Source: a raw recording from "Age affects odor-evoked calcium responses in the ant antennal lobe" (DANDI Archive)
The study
The authors image odour-evoked calcium signals in the antennal lobe of living clonal raider ants (Ooceraea biroi), about two weeks old (nurse-like) or two months old (forager-like), to ask whether odour coding differs with age. Ants receive five general odorants, two alarm pheromones or paraffin oil solvent; the odours are at 3% or 48%.

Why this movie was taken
It is one of many recordings across ants, ages and odours. This 60-day-old worker received 48% propionic acid, a general odorant, triggered from 2.4 to 7.4 s; the same ant has at least one other propionic acid recording. GCaMP6s (brighter when calcium rises) is in Orco-positive olfactory sensory axons in the glomeruli. Right antennal lobe, two-photon; up is lateral, right is anterior, though the picture may be rotated or mirrored. Top row: mean of 4 planes 25-70 µm deep; bottom: mean of 4 planes 85-130 µm deep. Left: fluorescence, contrast set separately per row; right: dF/F against the first 3 volumes (dark grey none, brighter a rise, black a fall). 40 volumes, 1.21 s apart, 0-47.18 s; 0.385 µm per pixel. Only 8 of 33 planes are used, so some glomeruli are missed. Planes are aligned in x and y only; depth shifts can cause flicker or mottling, and bleaching is uncorrected.

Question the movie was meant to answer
Does calcium in the glomeruli change when propionic acid is given to an older ant, and if so where, when and for how long?

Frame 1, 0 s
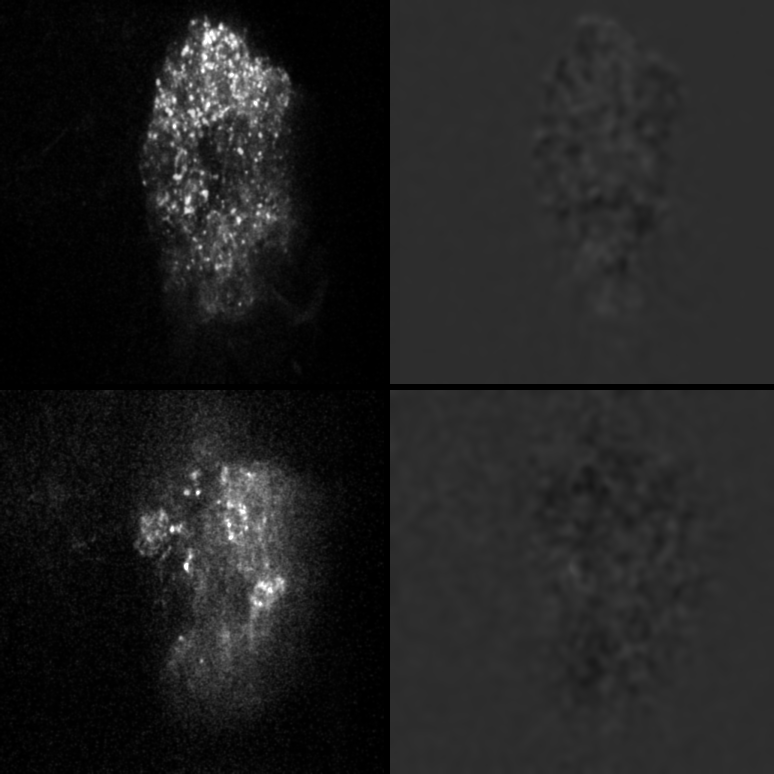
This is the first relay of the ant's sense of smell. Olfactory sensory neurons in the antenna send axons into the antennal lobe, where, as known from other insects, neurons sharing a receptor converge on the same glomerulus and pass their signal to projection neurons and local interneurons. Odour binding opens channels formed by an odorant receptor with Orco; spikes then reach the axon terminals, calcium enters and transmitter is released. GCaMP6s reports that presynaptic calcium, so a responding glomerulus should brighten as a compact patch. The test is which glomeruli respond to concentrated propionic acid in this old, forager-like worker, and for how long. In flies, many acids are detected largely by ionotropic receptors that do not need Orco, so the labelled axons may show only part of the response.

The lobe is now at rest, 2.4 s before the odour trigger. Resting GCaMP6s already outlines densely packed axon terminals as bright puncta in the superficial slab, while deeper labelling is hazier, with a few bright clusters, probably individual glomeruli or parts of them. No glomerulus-shaped dF/F patch stands out; the fine mottling is probably noise and slight movement, and this volume helps define the baseline, so values near zero are expected.

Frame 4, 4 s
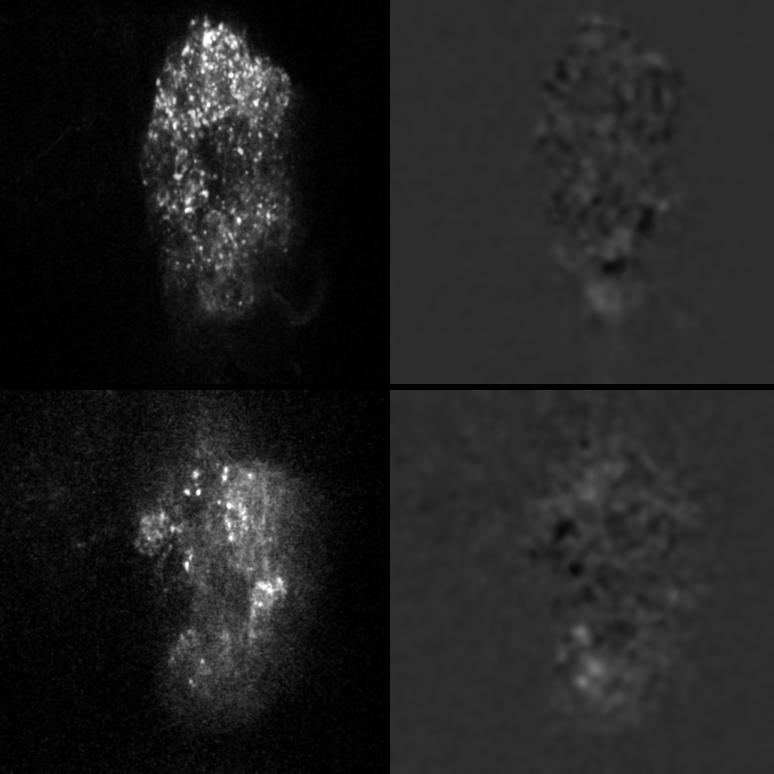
About 1.2 s after the odour trigger, some sensory axons at the probably medial end of the lobe may be starting to load calcium. The first three volumes stay flat, then GCaMP6s rises in a small group of patches in the deep slab and more weakly at the same end of the superficial slab. If propionic acid is driving this, spikes from a limited set of Orco-positive neurons are now opening calcium channels in their terminals, while most superficial axons show no coherent rise. This would be a fast arrival: in this ant's 3-hexanone recording, compact deep glomeruli first brighten about 3.6 s after the trigger, although the superficial medial tip there also brightens at 1.2 s.

Movement is a serious alternative. A fainter rise runs through much of the rest of the deep slab, toward the lateral end, as a shift in depth would give. Dark spots appear at the same moment beside the deep bright clusters, and new puncta come into view within the rising region. Suppressed resting activity could also lower calcium, but such small, sharp losses fit displacement better. A response should grow or persist as a compact patch during the pulse.

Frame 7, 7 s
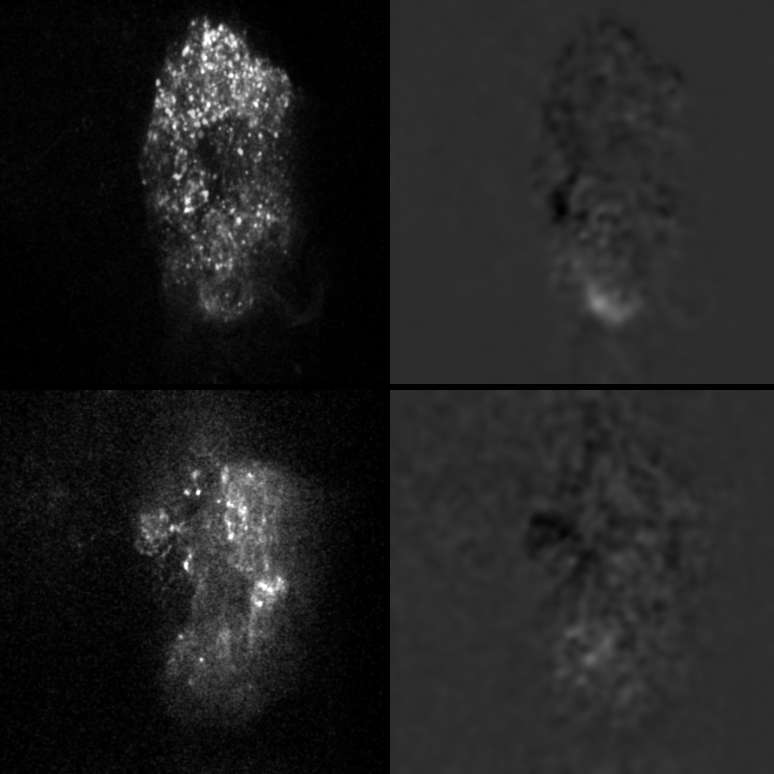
No Orco-positive glomerulus shows a clear, sustained calcium rise by the end of the pulse, although three places in the lobe deserve following. At the probably medial end, the superficial axons lose their early weak GCaMP6s rise, then brighten late in a compact crescent along the rim of one rounded, glomerulus-like structure. The deep axons at that end stay raised for two more volumes, then weaken. A newly recruited superficial glomerulus could explain the crescent, but the deep puncta and the mottling change together in this volume, so a depth shift may simply have exchanged tissue between planes. Persistence would favour calcium entry.

The probably posterior deep cluster dims progressively, from small spots to most of its area, and a patch of superficial axons on the posterior margin starts to lose signal over the same seconds. The deep loss weakens my earlier preference for displacement: odour-suppressed firing or, as in flies, presynaptic inhibition could lower terminal calcium, though a shift remains possible. Most other axons show no coherent rise, so any response is sparse.

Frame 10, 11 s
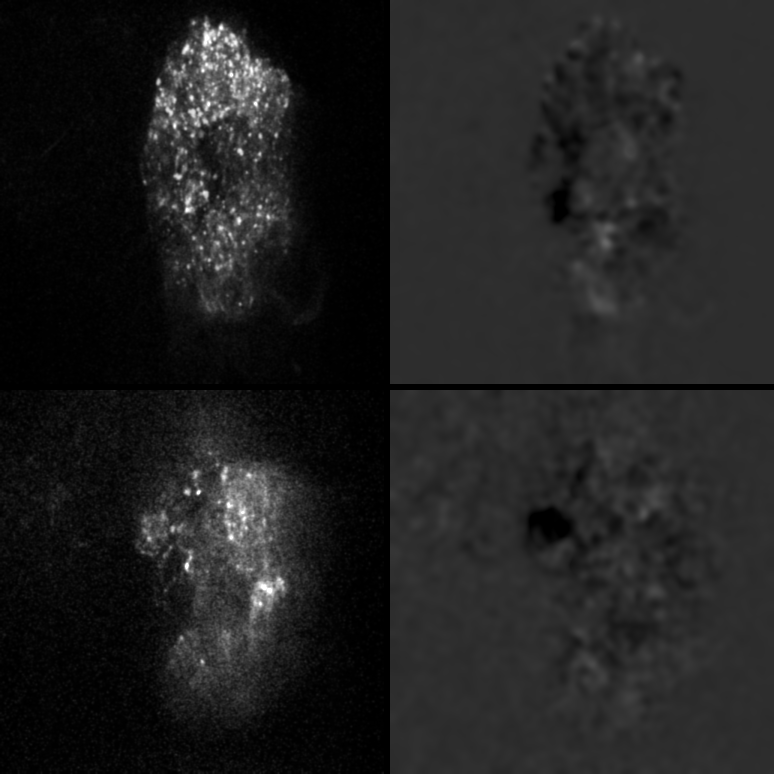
The deep posterior cluster, probably one glomerulus, loses still more GCaMP6s signal after the pulse ends at about 7.4 s. The loss breaks into patches at 8 s, then consolidates and is deepest at 11 s, while a small superficial patch at the same edge also darkens. Falling terminal calcium would fit sensory neurons that fire less after the odour, or lingering presynaptic inhibition. However, the deep loss now has a faint brighter margin on its medial side, and mottling has spread through the lobe, so part of the glomerulus may simply have moved out of the sampled planes.

At the medial end, the superficial crescent and the deep rise both last through 8 s and collapse by 10 s, as expected if calcium entry stops and calcium is cleared after odour offset. That persistence modestly supports a response, but a weaker superficial rise returns at 11 s as the rounded rim itself changes shape, which favours movement for that part. No broad activation of Orco-positive axons has appeared.

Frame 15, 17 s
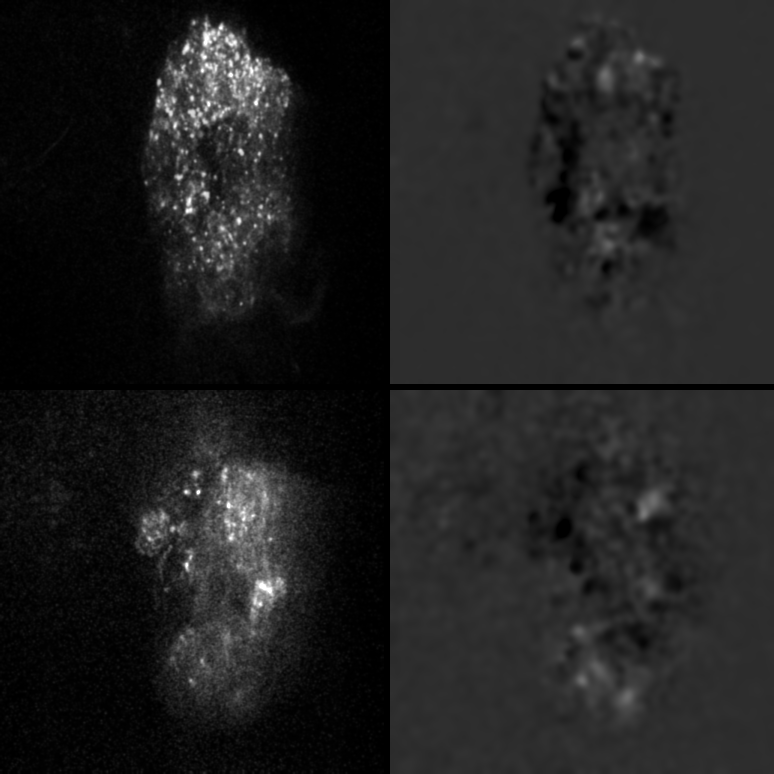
The deep posterior cluster regains only part of its GCaMP6s signal after the odour has ended. Its loss is deepest near 11 s, at about 24% below baseline, and is still about 16% by 17 s, with the darkest spot along its anterior edge. A suppressed glomerulus would recover this way if its sensory axons slowly resumed resting firing or presynaptic inhibition wore off, letting terminal calcium climb back. Tissue drifting back into the sampled planes would do the same, and the uneven, spotty recovery leaves that open. The superficial posterior axons do not recover: their dark patch deepens and the loss spreads along the margin.

The deep medial end brightens again at 12-13 s, fades by 16 s and returns at 17 s, without odour, as a rounded structure there becomes clearer. This weakens my earlier reading of its 10 s collapse as calcium clearance, and favours depth movement. A deep anterolateral patch also climbs gradually from 11-12 s, 4 to 5 s after the pulse, and a small superficial patch near the lateral end starts to brighten by 17 s. Drift probably explains much of this; late or spontaneous activity remains possible.

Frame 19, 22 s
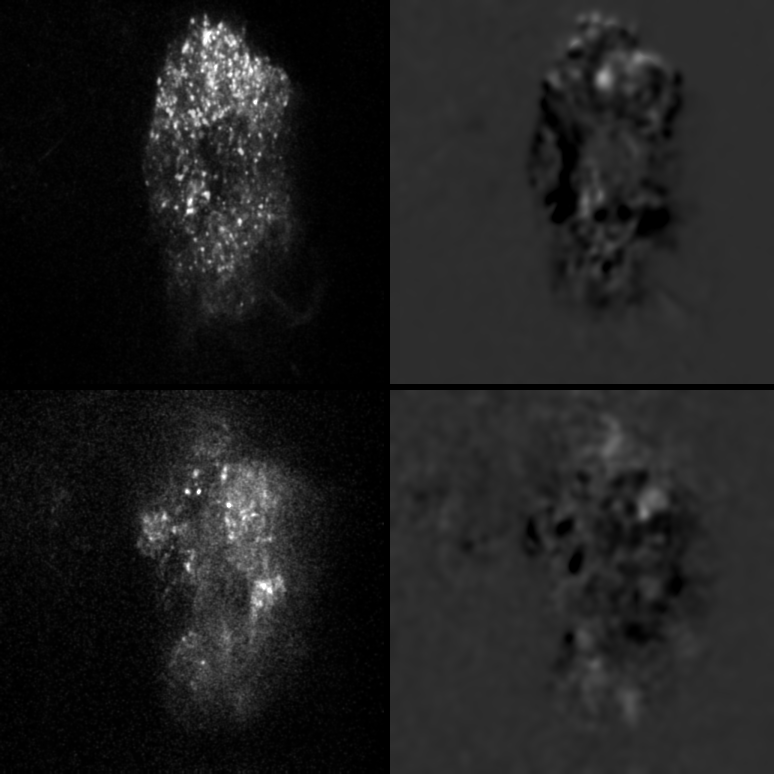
The lobe shows no renewed odour response here, 10 to 15 s after the pulse, and depth drift, with a marked step at 18 s, now probably dominates. Superficial axons lose GCaMP6s signal along both the posterior and anterior margins and in a band toward the medial end, where small losses merge and deepen. Falling calcium would not be expected to follow the lobe's outline, whereas tissue tilting or sinking out of the sampled planes would; bleaching may add to it.

One compact superficial patch near the lateral end brightens steadily, but curved bright and dark bands form beside it, so a glomerulus may be sliding into view there. The deep anterolateral patch peaks near 19-21 s and begins to fade by 22 s. Its length alone does not rule out calcium, because in this ant's 3-hexanone recording glomeruli stay raised for more than 20 s after the pulse. Its gradual start after odour offset is the stronger argument against a direct response, and it stays unresolved. The deep medial end fades by 19 s and partly returns.

The deep posterior cluster recovers a little further at first, then darkens again at its posterior edge by 22 s, so an edge shift contributes to its changes.

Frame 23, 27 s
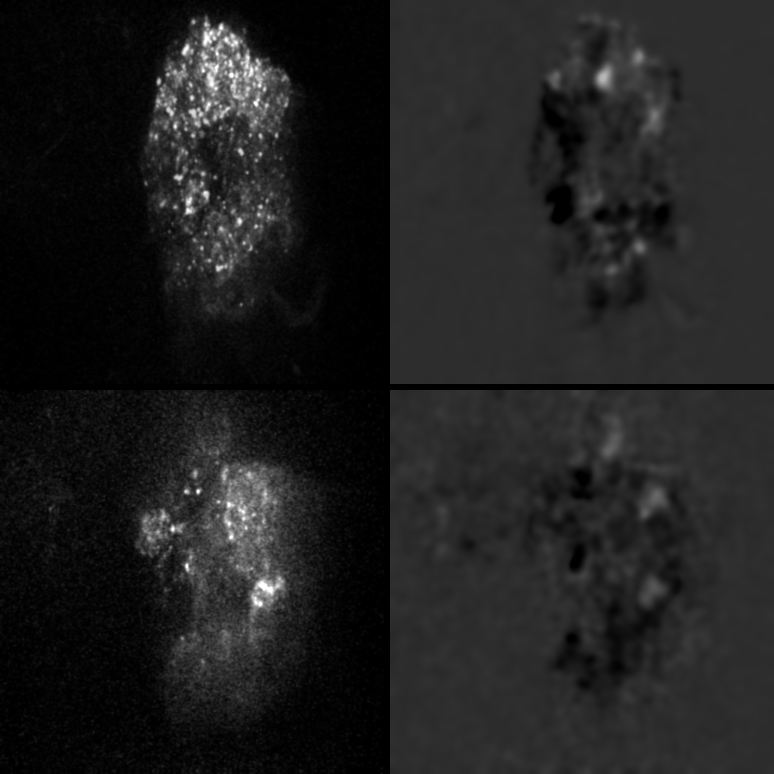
The axons show no new odour-locked calcium response 15 to 20 s after the pulse; tissue movement still explains most of the change. The main new event is in the anterolateral superficial axons: a spot of GCaMP6s signal that was below baseline at 22 s rises above it at 24 s and spreads by 27 s. Spontaneous firing could start this way, but so could the cap of a rounded glomerulus entering the planes.

At the deep medial end, signal weakens at 23 s, partly returns at 24 s, then falls below baseline by 27 s as the superficial medial tip also darkens. The deep posterior cluster stays within about a tenth of baseline, with small flickers that are too slight to read as suppression or recovery. A compact deep anterior cluster, probably part of a glomerulus, was faintly raised before a dip at 22 s; it recovers at 23 s and is a little brighter by 27 s. Late calcium entry is possible, but its anterior flank is dark for most of that time, as a shifted cluster would produce.

Superficial axons along the anterior margin regain signal while the posterior loss persists, so bleaching, which would not reverse, cannot be the main cause there. The lateral patches in both slabs persist.

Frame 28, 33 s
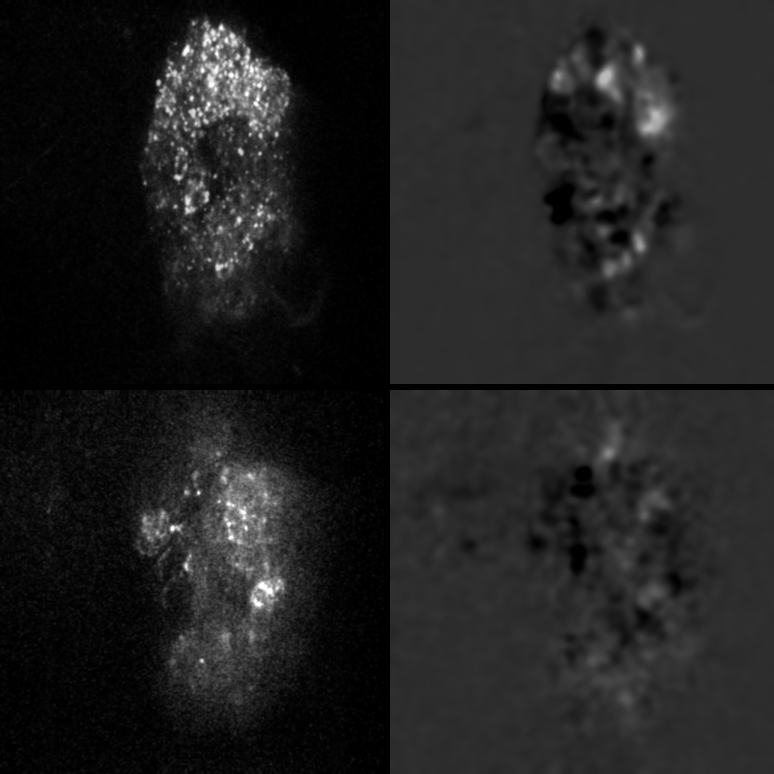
One patch of superficial axons, on the anterior side near the lateral end, keeps gaining GCaMP6s signal, most strongly by 33 s, and spreads outward from its medial half into a broad crescent. Late or spontaneous firing could load these terminals with calcium, but the rise began about 16 s after the pulse. By 33 s mottling also covers most of the superficial slab, another lateral patch brightens on the posterior side, and the deep anterior cluster looks more like a ring. Different cross-sections of glomeruli moving into the planes would explain all of these together.

The deep medial end rises from below to above baseline within one volume at 29 s, dips by 31 s and partly returns by 33 s. These reversals again favour movement. The deep anterolateral patch weakens further by 33 s and the deep anterior one slightly, so neither supports a lasting response, while the superficial posterior loss persists. No odour-locked activation has emerged.

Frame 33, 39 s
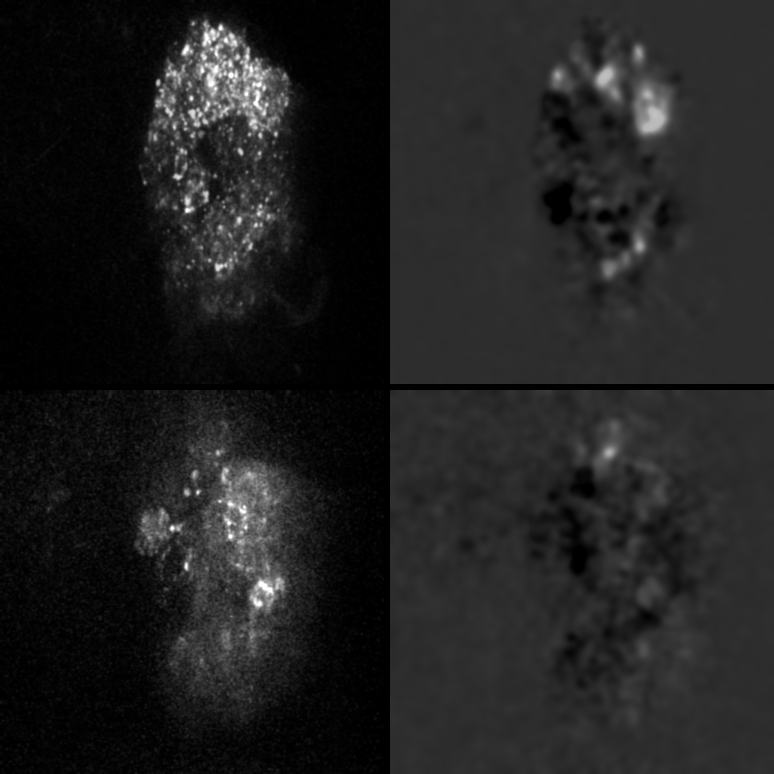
The superficial anterolateral crescent gains still more GCaMP6s signal and spreads outward and laterally between 33 and 39 s, leaving only a small darker pocket inside, so it now looks like most of a glomerulus in cross-section. Sustained firing could keep calcium high in these terminals, but this slow climb comes 25 to 32 s after the pulse. A rounded glomerulus sliding gradually into the sampled planes remains the better explanation, because its cross-section should widen in just this way; a small deep patch at the lateral tip strengthens slightly too, as a continuing tilt would allow.

The deep posterior cluster loses signal again from 34 s, most evenly at 36-38 s, and partly regains it by 39 s, when its ring-like outline looks more filled. That change of cross-section further weakens odour suppression as the cause. The deep medial end darkens at 35 s and stays mostly below baseline, while the superficial posterior loss persists. The Orco-positive axons still show no odour-locked activation, although ongoing movement could hide a weak one.

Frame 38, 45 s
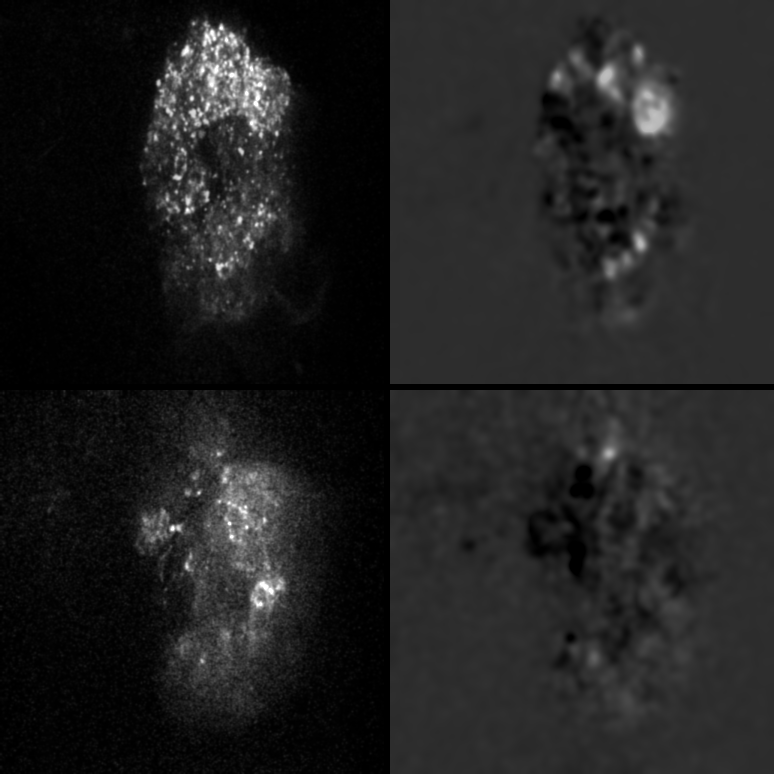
The anterolateral superficial axons now show raised GCaMP6s across nearly a whole oval: its centre has levelled off and its outer edge fills in, until it looks like an entire glomerulus in cross-section. Calcium spreading through one glomerulus's terminals could look like this, but the growth is slow and comes more than 30 s after the pulse, so a glomerulus sliding into the planes remains likelier.

The posterior superficial axons, whose loss I had called persistent, regain much of their signal by 42 s as the large dark patch breaks into spots. That reversal argues against bleaching as its main cause. Meanwhile the deep posterior cluster darkens again from 40 s, ending as a dark rim around a less affected centre, and neighbouring puncta lose signal sharply. Suppressed firing would not readily explain this edge pattern; displacement would.

Both slabs brighten at the medial end between 42 and 44 s, probably as tissue shifts. No odour-locked activation appears.

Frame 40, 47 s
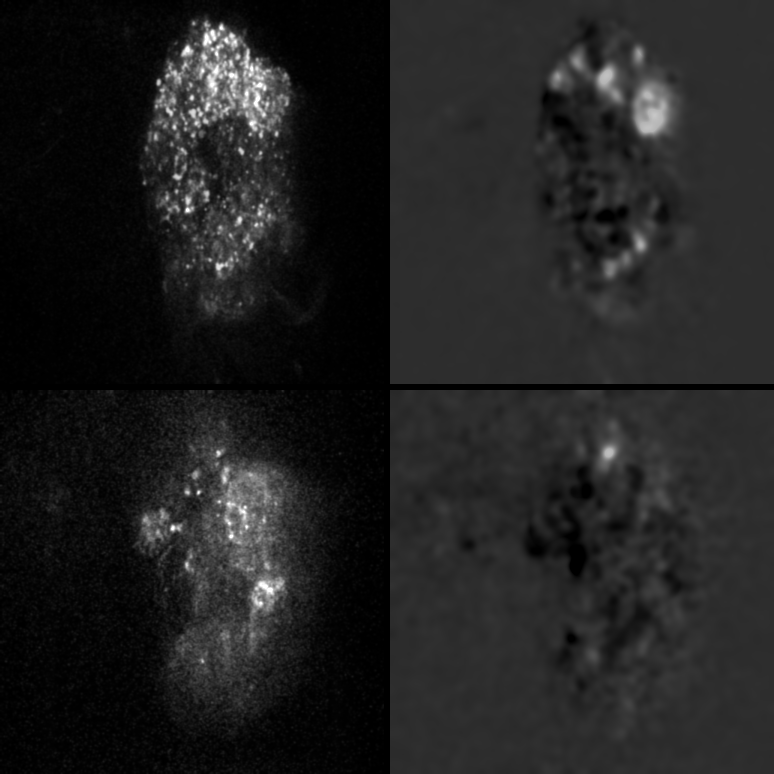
The movie ends with no convincing propionic acid response in the sampled Orco-positive axons. The anterolateral superficial oval holds its shape and raised GCaMP6s through 47 s. Steady firing could maintain such a plateau, but a glomerulus that has slid into the planes and stayed there fits its slow growth long after the pulse better. The same place brightens slowly in this ant's repeat propionic acid trial, yet from about 10 s there and about 24 s here, so it is not locked to the odour.

The deep posterior cluster partly regains signal, keeping its strongest loss at one edge, while neighbouring puncta stay dark or only partly recover. The deep medial end darkens at 46 s and partly returns by 47 s, again suggesting small depth shifts.

The clearest odour-timed rise is the medial one at 4-8 s. In the repeat the deep medial end also brightens, but mainly for one volume at 6 s, so the rise stays unresolved. By contrast, 3-hexanone raises several compact deep glomeruli in this ant by about half, at places that stay near baseline on average here, so the axons can report a strong response. Weak responses may be hidden by movement, lie in unsampled glomeruli, or travel in unlabelled ionotropic-receptor neurons. One ant cannot show an effect of age.

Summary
Olfactory sensory axons carry odour signals from the antenna to glomeruli, where calcium entering their terminals triggers transmitter release. GCaMP6s in the Orco-positive axons reports that calcium.

The lobe was flat at baseline (0 s). From 4 to 8 s, around the odour pulse, axons at the probably medial end brightened weakly. Over the same period a deep posterior cluster, probably one glomerulus, and a superficial posterior patch dimmed. The deep loss was deepest at 11 s, about 24%, and only about a third of it had reversed by 17 s. The medial rise and the deep loss later recurred without odour, which points towards tissue moving in depth, although early excitation or suppression cannot be excluded.

By 22 s superficial axons had lost signal along the lobe's margins, and the posterior patch largely recovered by 42 s, so bleaching was not its main cause. From about 24 s an anterolateral superficial spot strengthened, spread outward and formed a filled oval by 47 s. Slow drift of a rounded glomerulus into the planes explains this best; late activity in its terminals is less likely.

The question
The movie answers the question only partly. It shows no broad or strong propionic acid response in the sampled Orco-positive axons, but cannot exclude a weak one. The same ant's 3-hexanone recording shows what a strong response looks like: several compact deep glomeruli rise by about half, from 6 s, and outlast the pulse by more than 20 s. Here those places stay near baseline on average. The clearest odour-timed rise is at the medial end, from 4 to 8 s; it fell by 10 s and returned at 12-13 and 17 s. In the repeat propionic acid trial that deep end brightened mainly for one volume at 6 s, which leaves it unresolved. The posterior loss at 11 s could be suppression, but its patchy recovery and later reversals favour movement. A deep anterolateral patch that rose from 11-12 s and faded after 21 s is also unresolved. The largest rise (39 and 47 s) began about 16 s after the pulse here but only 2 to 3 s after it in the repeat, so it is not a normal odour response. Unsampled glomeruli and unlabelled ionotropic-receptor neurons remain untested, and one ant cannot show an effect of age.

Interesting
1. The anterolateral glomerulus brightens first in its medial half and centre, then outward to its edge. A rounded glomerulus entering the planes would widen this way; activity spreading among its terminals could too. It does not suggest terminals confined to an outer shell, as sensory axons mostly are in honeybee glomeruli (PMC4148592). Moderate confidence in the order, low in the cause. Imaging with finer depth steps and a calcium-insensitive reference fluorophore would test it.

2. The deep posterior cluster loses signal during and just after the pulse, and again later. Lateral presynaptic inhibition, known at fly sensory terminals (PMC4994068), could lower its calcium. Low confidence: in the repeat trial it dims slowly, and only from about 12 s. Repeated odour and solvent trials, motion-corrected in three dimensions with a reference fluorophore, would separate inhibition from movement; blocking GABA receptors should abolish a real loss.

3. A few deep clusters stand out at rest. Their neurons may fire more without odour, have denser terminals or express more GCaMP6s. One of them, the bright anterior cluster, responds strongly to 3-hexanone, so its signal is functional. Moderate confidence in the difference, low in its cause, since scattering dims deep tissue unevenly. Comparing the clusters with a reference fluorophore, before and after silencing the antenna, would help.

